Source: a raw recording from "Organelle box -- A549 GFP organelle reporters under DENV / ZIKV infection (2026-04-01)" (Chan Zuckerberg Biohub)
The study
Live A549 human lung adenocarcinoma cells, each well carrying one GFP-tagged organelle marker (SEC61B, TOMM20, EEA1 or CLTA), were imaged in 3D every 6 h on a spinning-disk confocal, uninfected or infected with dengue or Zika virus, in replicate wells.

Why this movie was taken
It is one field of many in a general imaging collection and was not chosen for what it shows; it may be uneventful. Well B3, dengue virus added; dose not given. Left panel: GFP-TOMM20 (mitochondrial outer membrane), a maximum projection that may not span the cells' whole depth, gamma 0.7; the brightest parts can saturate. Right panel: label-free phase of the same field, one plane. No channel reports which cells are infected. Only 4 frames, at 0, 6, 12 and 18 h after the first; filming began a few hours after virus was added (exact delay not given). Scale 0.352 µm per pixel. Contrast is fixed; bleaching, drift and focus are uncorrected. Cells can move, divide or detach unseen between frames. Uninfected and Zika fields were filmed for comparison.

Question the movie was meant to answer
In a well given dengue virus, what happens, if anything, to the mitochondrial marker's distribution and brightness, and to the cells' shape and number, over 18 h?

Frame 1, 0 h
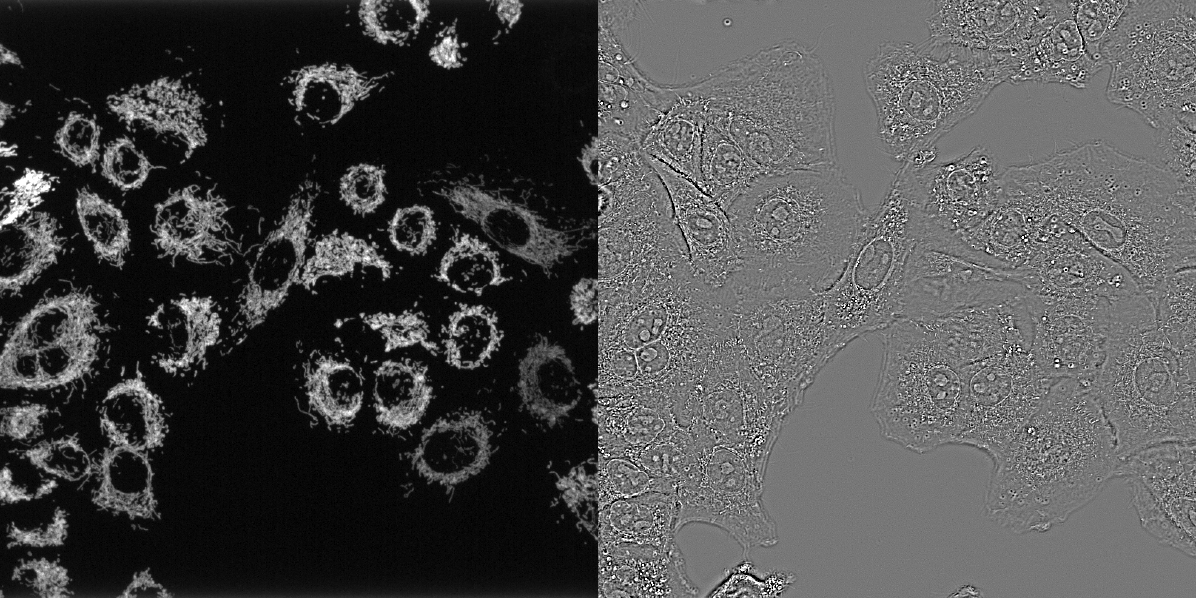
A549 cells, a lung adenocarcinoma line, grow here as flat epithelial islands, and GFP-TOMM20 marks the outer membrane of their mitochondria. TOMM20 is a receptor of the complex that imports nuclear-encoded proteins. The network is normally remodelled by fusion, fission and transport along microtubules. Dengue virus replicates on ER membranes, which touch mitochondria. In other work dengue has been reported both to elongate mitochondria, by reducing DRP1-driven fission (reviewed in PMC12469820), and to cleave mitofusins, which would favour fragments (PMC4696832), so either direction is possible here.

A few hours after virus was added, the cells look healthy: in phase they are well spread, with clear nuclei and nucleoli, broad thin lamellae and few rounded cells. Most mitochondria ring the nucleus or gather on one side of it, leaving the outer cytoplasm sparsely populated. Shapes already vary, with long tubules fanning out in some cells and short, crowded pieces in others. One large cell is most likely multinucleate: phase shows three nuclei pressed together, each with its own outline and nucleoli, and mitochondria thread between them. Marker brightness also differs between cells, most likely through uneven expression of the tagged protein. This diversity is the starting point, and it cannot be used to tell which cells are infected.

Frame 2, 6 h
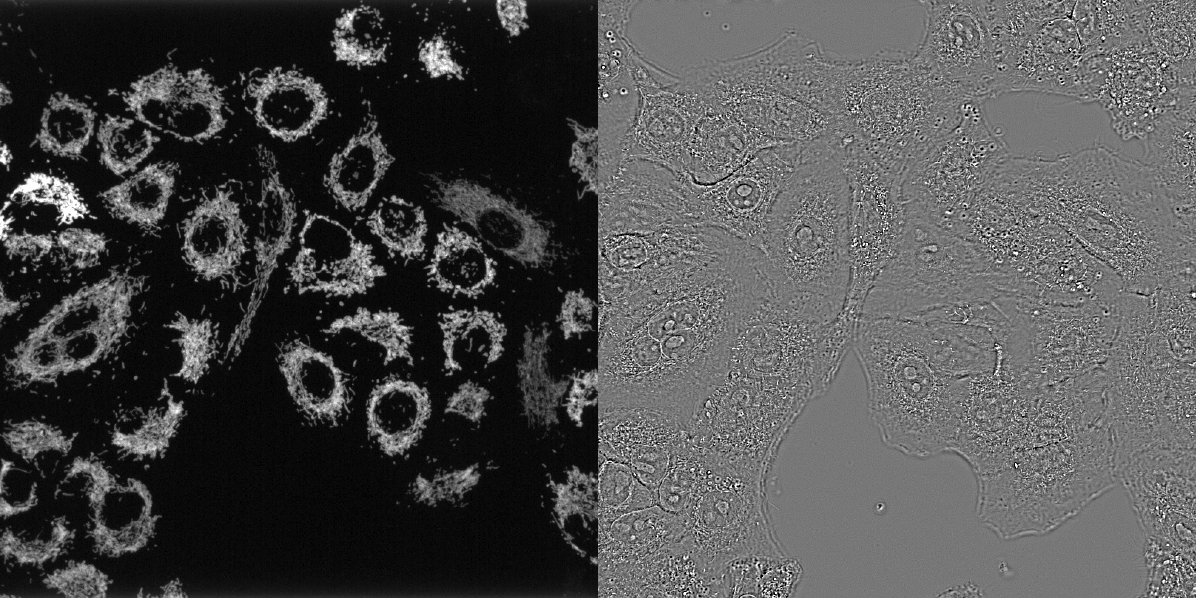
The cells are still behaving like a healthy epithelium: they migrate, close gaps and divide, with no sign of widespread damage. In phase, the cleft between the two upper islands has filled with spread cytoplasm, cell-free ground has shrunk from about 25% to 18% of the field, and nearly all cells remain flat, with no wave of rounding or loss. A cell at the edge of the lower cleft has very probably divided: one broad ring of dim mitochondria has become two smaller, equally dim clusters, with a straight new cell boundary between them and a combined TOMM20 signal close to the original.

Mitochondria follow these shape changes. The spindle-shaped cell at the centre has narrowed and drawn out a long tail, filled with mitochondria lined up along its axis, probably along bundled microtubules. Its apparent neighbour, which had long tubules fanning outward, now carries a more compact ring of shorter pieces. Fission, retraction or a new cell shape could each produce that, and other cells keep dense tubular networks, so the field shows no common shift toward elongation or fragmentation. The large cell keeps its three nuclei. TOMM20 brightness still differs between cells without a clear overall change, so nothing here points specifically to dengue.

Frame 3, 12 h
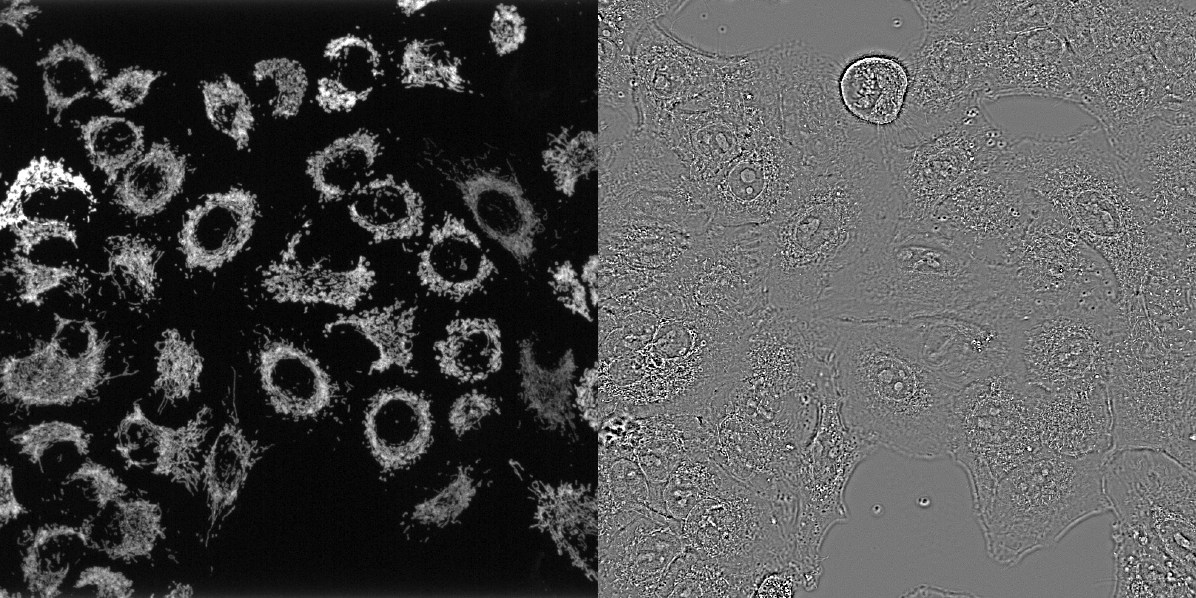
The sheet is still expanding and probably dividing, with no collective sign of viral damage. Cells have advanced into the lower cleft and the upper-right gap has shrunk, leaving about 10% of the field bare. The spindle-shaped cell has left the centre, and a similar elongated cell now borders the lower gap. They may be the same cell, having crawled nearly 90 µm, but six hours between frames leaves that unproven.

One cell near the top has rounded into a smooth sphere about 23 µm across, its mitochondria in a crescent and fine fibres radiating from its rim. Mitotic rounding fits best, since such retraction fibres commonly anchor a cell that rounds up to divide and no blebbing shows, but early death is not excluded and chromosomes are unlabelled. A small refractile clump at the left edge could be a dying cell or debris.

The cell with three nuclei now has mitochondria massed on one side, leaving one nucleus clear in the marker signal. Some cells, including the brightest, carry shorter, rounder pieces, while others keep long tubules. Mitochondrial remodelling thus remains cell-specific and cannot be attributed to dengue.

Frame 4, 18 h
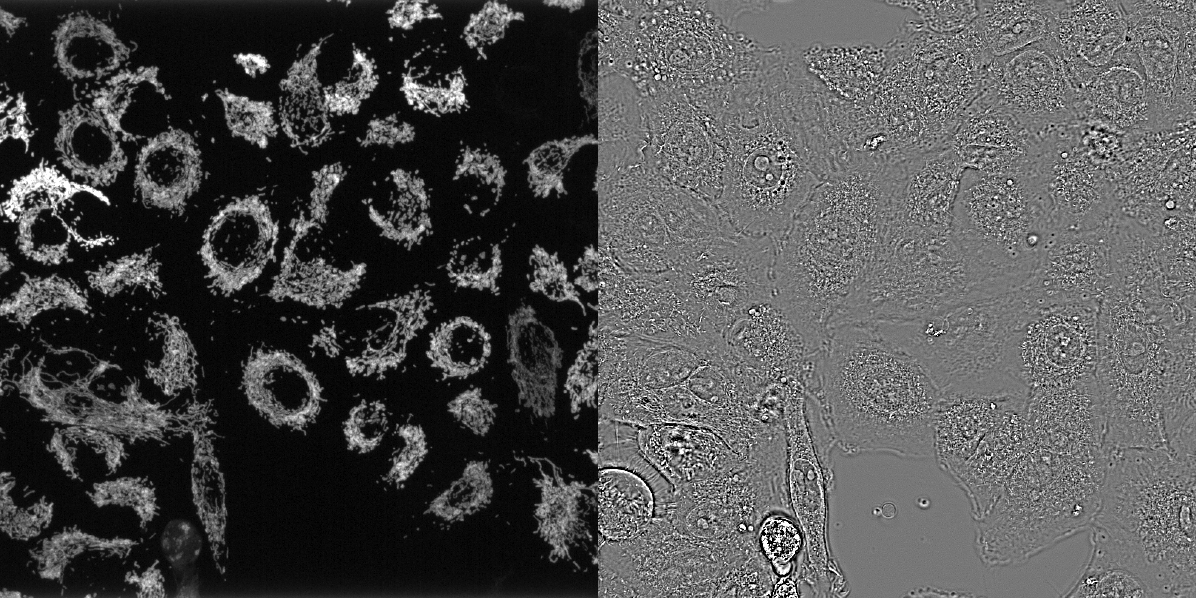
The sheet keeps closing and most cells still look viable: the upper-right gap has filled, about 7% of the field is bare, and mitochondria remain in intact networks without a shared shift in shape or brightness. Proliferation continues. Beside the lower cleft, one large ring-shaped network has been replaced by two half-sized ones, with a straight cell boundary between them and a combined TOMM20 signal close to the original, so that cell has very probably divided. The smooth sphere near the top is gone; a flat cell with similarly dim TOMM20 and a compact, brighter one lie at its place. It has probably spread again, but no clear daughter pair shows, and detachment between frames is not excluded.

The strongest remodelling is in the cell with three nuclei. Its mitochondria have become a band of long, nearly parallel tubules, with thin strands arching around the nuclei, probably because the cell stretched and its microtubules aligned. Less fission could contribute. The brightest cell has extended two narrow arms of mitochondria around a neighbour, and the spindle-shaped cell is slimmer still.

Beside the spindle, a refractile round cell shows dim, diffuse TOMM20 signal with a few clumps instead of tubules. It is probably dying, though part of it may lie outside the projected depth. The smooth round cell at the left edge is different: it keeps a well-labelled network and is ringed by retraction fibres, so it is probably rounding for mitosis. Uninfected fields also hold occasional rounded and refractile cells, so these isolated changes do not establish a dengue effect.

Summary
A549 cells keep a mitochondrial network whose layout reflects fusion, fission and transport along microtubules, and so tends to follow cell shape. GFP-TOMM20 shows this network by its outer membrane. At 0 h, flat epithelial islands already held both long tubules and short, crowded pieces, mostly around or beside nuclei. By 6 h, cells had spread into the cleft between the upper islands, the central spindle-shaped cell had narrowed, its mitochondria lined up along its tail, and one cell beside the lower cleft had very probably divided. At 12 h the sheet was still advancing, and one cell had rounded into a sphere, most likely for mitosis. By 18 h that sphere was gone, a second cell beside the lower cleft had very probably divided, another had rounded at the left edge with its network intact, and the upper-right gap had filled, though the lower cleft and a top gap remained open. One cell with three nuclei had reorganised its mitochondria into a band of parallel tubules, and one refractile round cell with diffuse TOMM20 was probably dying. Cell-free ground fell from about 25% to 7% of the field, so the sheet behaved as a motile, proliferating epithelium throughout.

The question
The movie answers this partly. It describes what happened in the well, but cannot say what dengue did. Across all four frames, TOMM20 shows no shared fragmentation, elongation, collapse or brightness change: typical mitochondrial brightness stays within about 5%, while the area mitochondria cover rises from 20% to 26% of the field as cells fill it. Rearrangements are confined to individual cells, most clearly at 18 h. Cells mostly stay spread, with no wave of rounding or loss. Separate marker-bearing bodies rise from 29 to 37, an undercount because touching cells merge, and migration across the field edge adds to the two probable divisions. An uninfected field behaves alike: mitochondrial area rises (15% to 24%), brightness is steady, gaps close, both long tubules and short pieces occur, and isolated cells round up. One such field cannot exclude a modest difference. An absent or low infection, a subtle effect or a later one all remain possible; impaired mitochondrial mixing in A549 cells was reported 24 h after a high dose (PMC4696832). Infection staining and more matched uninfected fields are needed.

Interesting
1. The cell with three nuclei goes from mitochondria threading between them (0 and 6 h), to a one-sided mass (12 h), to parallel tubules (18 h). Stretching with microtubule alignment could explain this, as could reduced fission. I am confident of the rearrangement, but not its cause. Nuclear and tubulin labels, frequent imaging and DRP1 perturbation would test it.

2. The brightest cell carries thick, crowded mitochondria, with two arms extended by 18 h, while the dimmest cells keep fine filaments. High TOMM20 expression may itself cluster mitochondria, but that is a guess. Confidence is low, because saturation also thickens them. Unsaturated imaging of cells sorted by expression, with an independent mitochondrial dye, would test it.

3. Two round cells at 18 h differ in their mitochondria. The refractile one beside the spindle has dim, diffuse TOMM20, suggesting that its network broke down or the marker left mitochondria during death; the smooth one at the left edge keeps its network and retraction fibres, as expected for mitosis. Confidence is moderate for both fates and low for the death mechanism. Full-depth imaging with chromosome, membrane-potential, caspase and viral-antigen labels would help.

